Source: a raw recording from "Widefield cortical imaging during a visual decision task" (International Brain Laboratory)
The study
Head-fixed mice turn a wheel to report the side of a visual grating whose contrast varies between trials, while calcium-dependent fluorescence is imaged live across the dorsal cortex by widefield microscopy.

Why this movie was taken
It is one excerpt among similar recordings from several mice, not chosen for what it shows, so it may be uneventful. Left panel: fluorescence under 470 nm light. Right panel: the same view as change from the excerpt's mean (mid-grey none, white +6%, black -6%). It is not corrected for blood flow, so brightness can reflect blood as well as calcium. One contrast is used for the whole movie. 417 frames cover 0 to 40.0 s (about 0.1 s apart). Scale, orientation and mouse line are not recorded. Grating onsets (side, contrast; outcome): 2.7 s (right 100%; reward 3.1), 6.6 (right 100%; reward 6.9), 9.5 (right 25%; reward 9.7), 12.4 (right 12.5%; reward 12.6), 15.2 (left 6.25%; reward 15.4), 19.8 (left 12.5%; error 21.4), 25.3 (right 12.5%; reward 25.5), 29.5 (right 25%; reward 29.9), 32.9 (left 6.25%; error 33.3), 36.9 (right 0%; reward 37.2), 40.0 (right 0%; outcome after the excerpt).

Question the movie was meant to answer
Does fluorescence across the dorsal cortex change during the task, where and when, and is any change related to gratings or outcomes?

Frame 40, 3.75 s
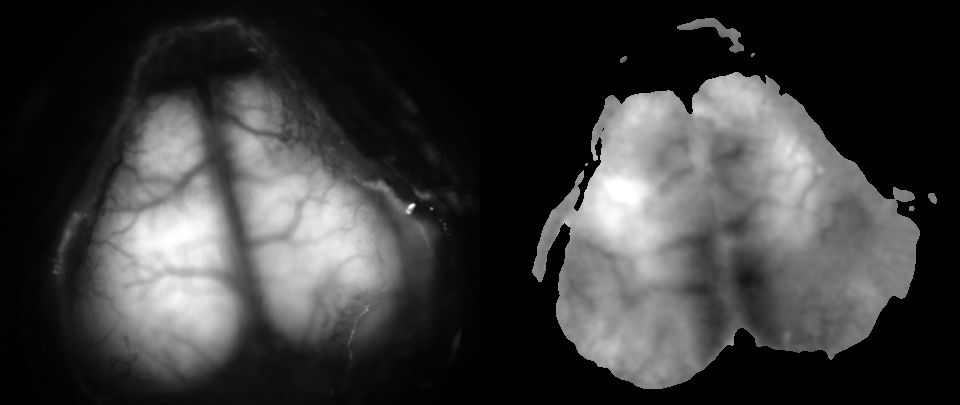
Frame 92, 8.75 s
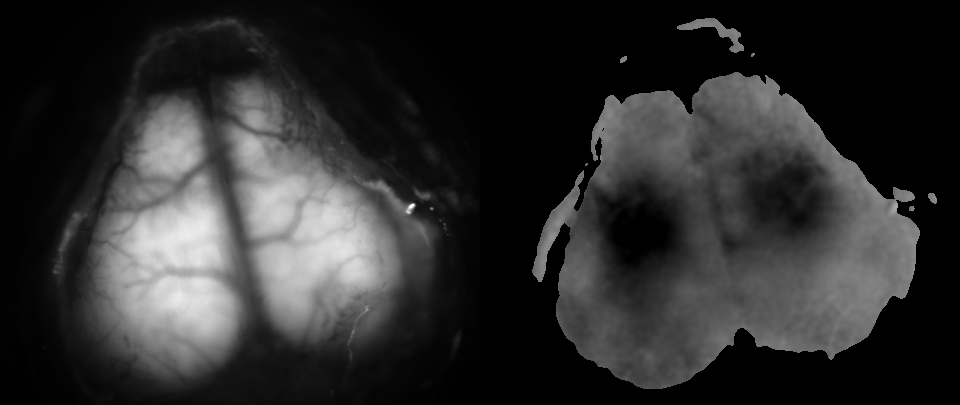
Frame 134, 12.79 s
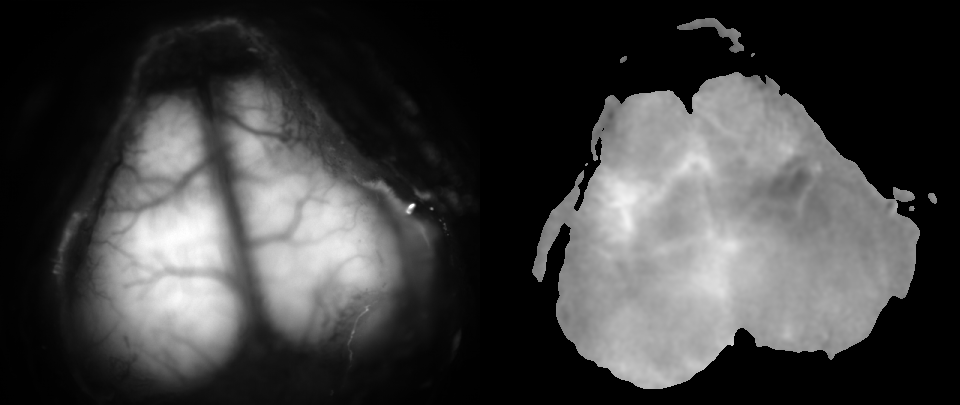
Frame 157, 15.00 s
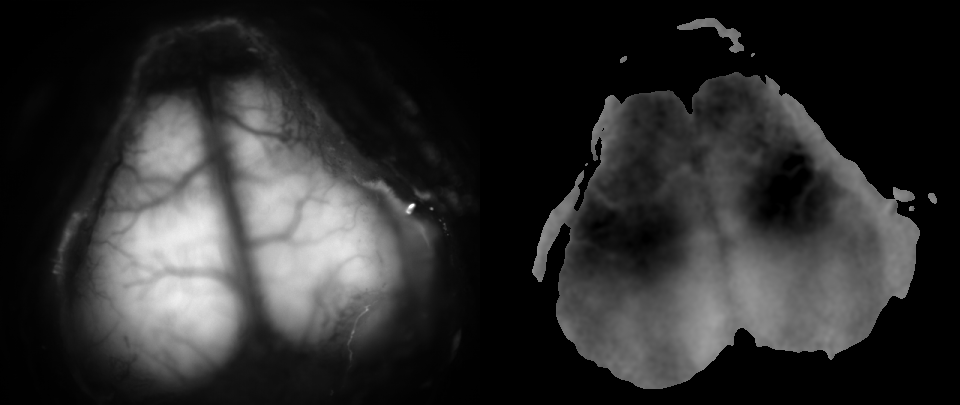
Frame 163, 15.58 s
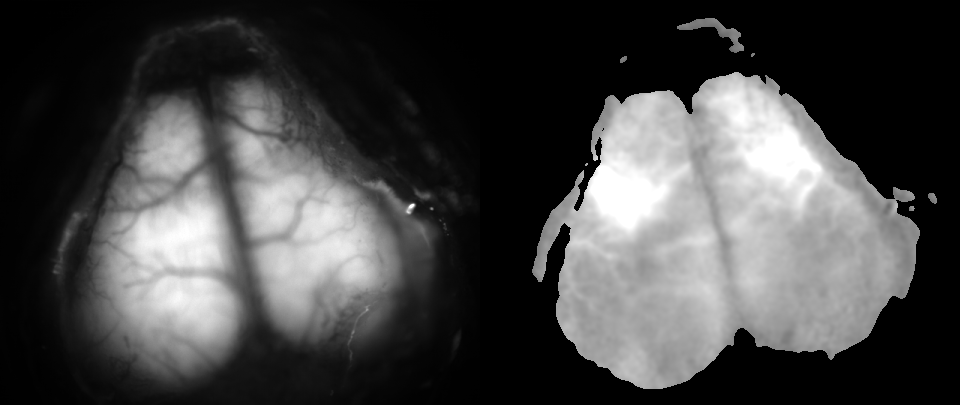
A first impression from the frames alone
Somatomotor surges separate long waits from short waits after reward. Seen, using the listed times: after four rewards the next grating came within 2.6-2.8 s (after 6.9, 9.7, 12.6 and 37.2 s), and no new paired mid-lateral surge fills the wait. After the other four it came 3.0-4.4 s later (after 3.1, 15.4, 25.5 and 29.9 s), and each wait contains a broad or paired surge (about 5.0, 18.6-19.0, 28.2-28.9 and 32.5 s). Both error intervals (3.9 and 3.6 s) also contain sustained activation. Established: the task delays the grating until the wheel has been still. Inference: these surges may mark movement that restarts the wait, so cortex would partly set the trial clock. Longer waits also give more chance to see a surge, and there are only eight.

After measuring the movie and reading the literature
Between-trial cortical surges track waits in one mouse
In one 40-second recording, all four longer pauses after reward contained a bright surge on both sides of the mouse's cortex and none of the four shorter ones did so clearly, but recordings from three other mice (24 pauses after reward) show no such link, and wheel movement, the proposed reason, could not be checked.

Against the claim first: the link between surges and waits appears in 1 of 4 mice, and the wheel trace and blood-corrected signal that would test its proposed cause are not in the data.

While a mouse waits for its next grating, two mirror-image regions, probably somatomotor cortex (inferred from position), brighten and dim together (r=0.95), largely with the rest of the cortex (r=0.88).

In this excerpt the first reader's description holds. All four long reward waits (3.0-4.4 s) contain a surge; the four short ones (2.6-2.8 s) do not, apart from a smaller rise near 14.4 s. Longer waits give more chance to catch a surge, but a null that keeps this advantage rarely matches the split (p=0.016). At equal elapsed times the signal before gratings is 1.15 SD lower than in trials still waiting, and this does not depend on any one trial or on the quiet stretch at 8-15 s. It is also present in visual cortex, and one fixed-window test gives only p=0.057. All tests follow a pattern chosen by eye.

FD_14, FD_21 and FD_36 give -0.20, 0.00 and +0.27 SD, pooled +0.04 over 24 comparisons (null SD 0.19). An effect of the main movie's size would have been plain.

The idea that surges mark movement restarting the wait is untested and strained. In the published task, gratings follow 0.4-0.7 s of wheel stillness; that these values apply here is assumed. Yet 2 of the 4 long waits ended with the patches bright, and over the four movies 8 of 44 gratings did. In FD_36 the patches rise before 10 of 12 gratings (+1.08 SD, p=0.003). So brightness need not mean a turning wheel, though slow indicator decay blurs the timing. The seven error waits of 3.6-4.1 s fit a longer published timeout.

The displays cannot easily have made the timing: one mean is subtracted throughout, and the left panel agrees. Taking a 40 s excerpt with eight waits could have, by chance. Blood flow is uncorrected.

The nearest paper opened, PMC8324299, already shows widespread action-related activity in a wheel task and no change in responding when MOp or SSp is inactivated. What is left as new is one mouse's coincidence between surges and wait length. I put chance or shared arousal at about 50% and a link specific to this mouse and session at about 40%. A cortical trial clock has no support here.

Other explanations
1) In FD_28 in this session, surges accompany movement that restarts the stillness timer. For: risk-set and equal-time results in the main movie; the published rule, 0.4-0.7 s still with reset, assumed to apply here. Against: 0 of 3 repeats; in 2 of 4 long waits the grating (6.6 and 32.9 s) came with the patch still high (0.93 and 1.03 SD in the last 0.4 s), and before 19.8 s it fell below 0.5 SD only 0.28 s earlier; only the wait ending at 29.5 s shows a clear fall (0.56 s). Slow indicator decay could explain 19.8 s, hardly a sustained or rising 32.9 s. About 40%; no wheel data.
2) Activity itself sets the trial clock. Untested. PMC8324299 reports no change in Go/NoGo choice on MOp/SSp inactivation, only indirect evidence. About 2%.
3) Blood flow or brain displacement. Sharp midline flashes accompany some surges, but the displacement proxy correlates 0.23 with the patch and shows no wait effect (-0.08, p=0.73). Signal is not blood-corrected. About 8% as main cause.
Errors: waits of 3.6-4.1 s in all four movies (7 errors) are most simply the longer published timeout, not surges.

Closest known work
Nearest: PMC8324299 (opened): same wheel task family, widefield imaging, trials gated by wheel stillness, widespread action-related activity strongest in MOp/SSp, no Go/NoGo effect of inactivating them; differs in studying choice movements, not wait length. Left as new: only the coincidence of surges with wait length in 8 waits of one mouse. PMC7758730 (opened): widefield in the enforced quiescent period, engagement effects strongest in somatomotor cortex; differs in analysing 3-6 Hz power and choice/miss. PMC9671502 (opened): widefield before self-initiated pulls and spontaneous limb movement; no stillness timer. PMC8137147 (opened): 400-700 ms timer reset by movement and error timeout; no imaging in the passages read. PMC12408349 (opened): same task, Neuropixels. PMC12005370 (not opened, abstract): waiting in rats, lesions implicate striatum.

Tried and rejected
Rank correlations of wait with patch, whole-cortex, visual and image-speed signals in three windows: all rewards, patch 1.8-2.5 s, r=0.13, p=0.48; the only nominal pooled patch result is opposite in sign (others, 0-1 s, r=-0.42, p=0.050), uncorrected among many. Matched-window maximum/rise pooled p=0.43/0.44; other mice p=0.95/0.68. FD_36 rise goes the opposite way (rho -0.66, p=0.037). Rejected: one quiet stretch (8-15 s) makes the main-movie effect (still -1.12 without it). Positive control (rise after gratings): found in FD_21 (+1.52) and FD_36 (+0.85, p=0.016), but not significant in FD_28 (p=0.09) or FD_14 (p=0.15). Registration in a check failed; replaced in a check.
Processing artefacts: the right panel subtracts one excerpt mean, which cannot create timing; it clips at +/-6%, but the left panel gives the same result (-1.23). No duplicate frames; jitter about 0.04 px. Excerpting matters: eight waits from one 40 s window can give a chance split. Trial times are rounded to 0.1 s.

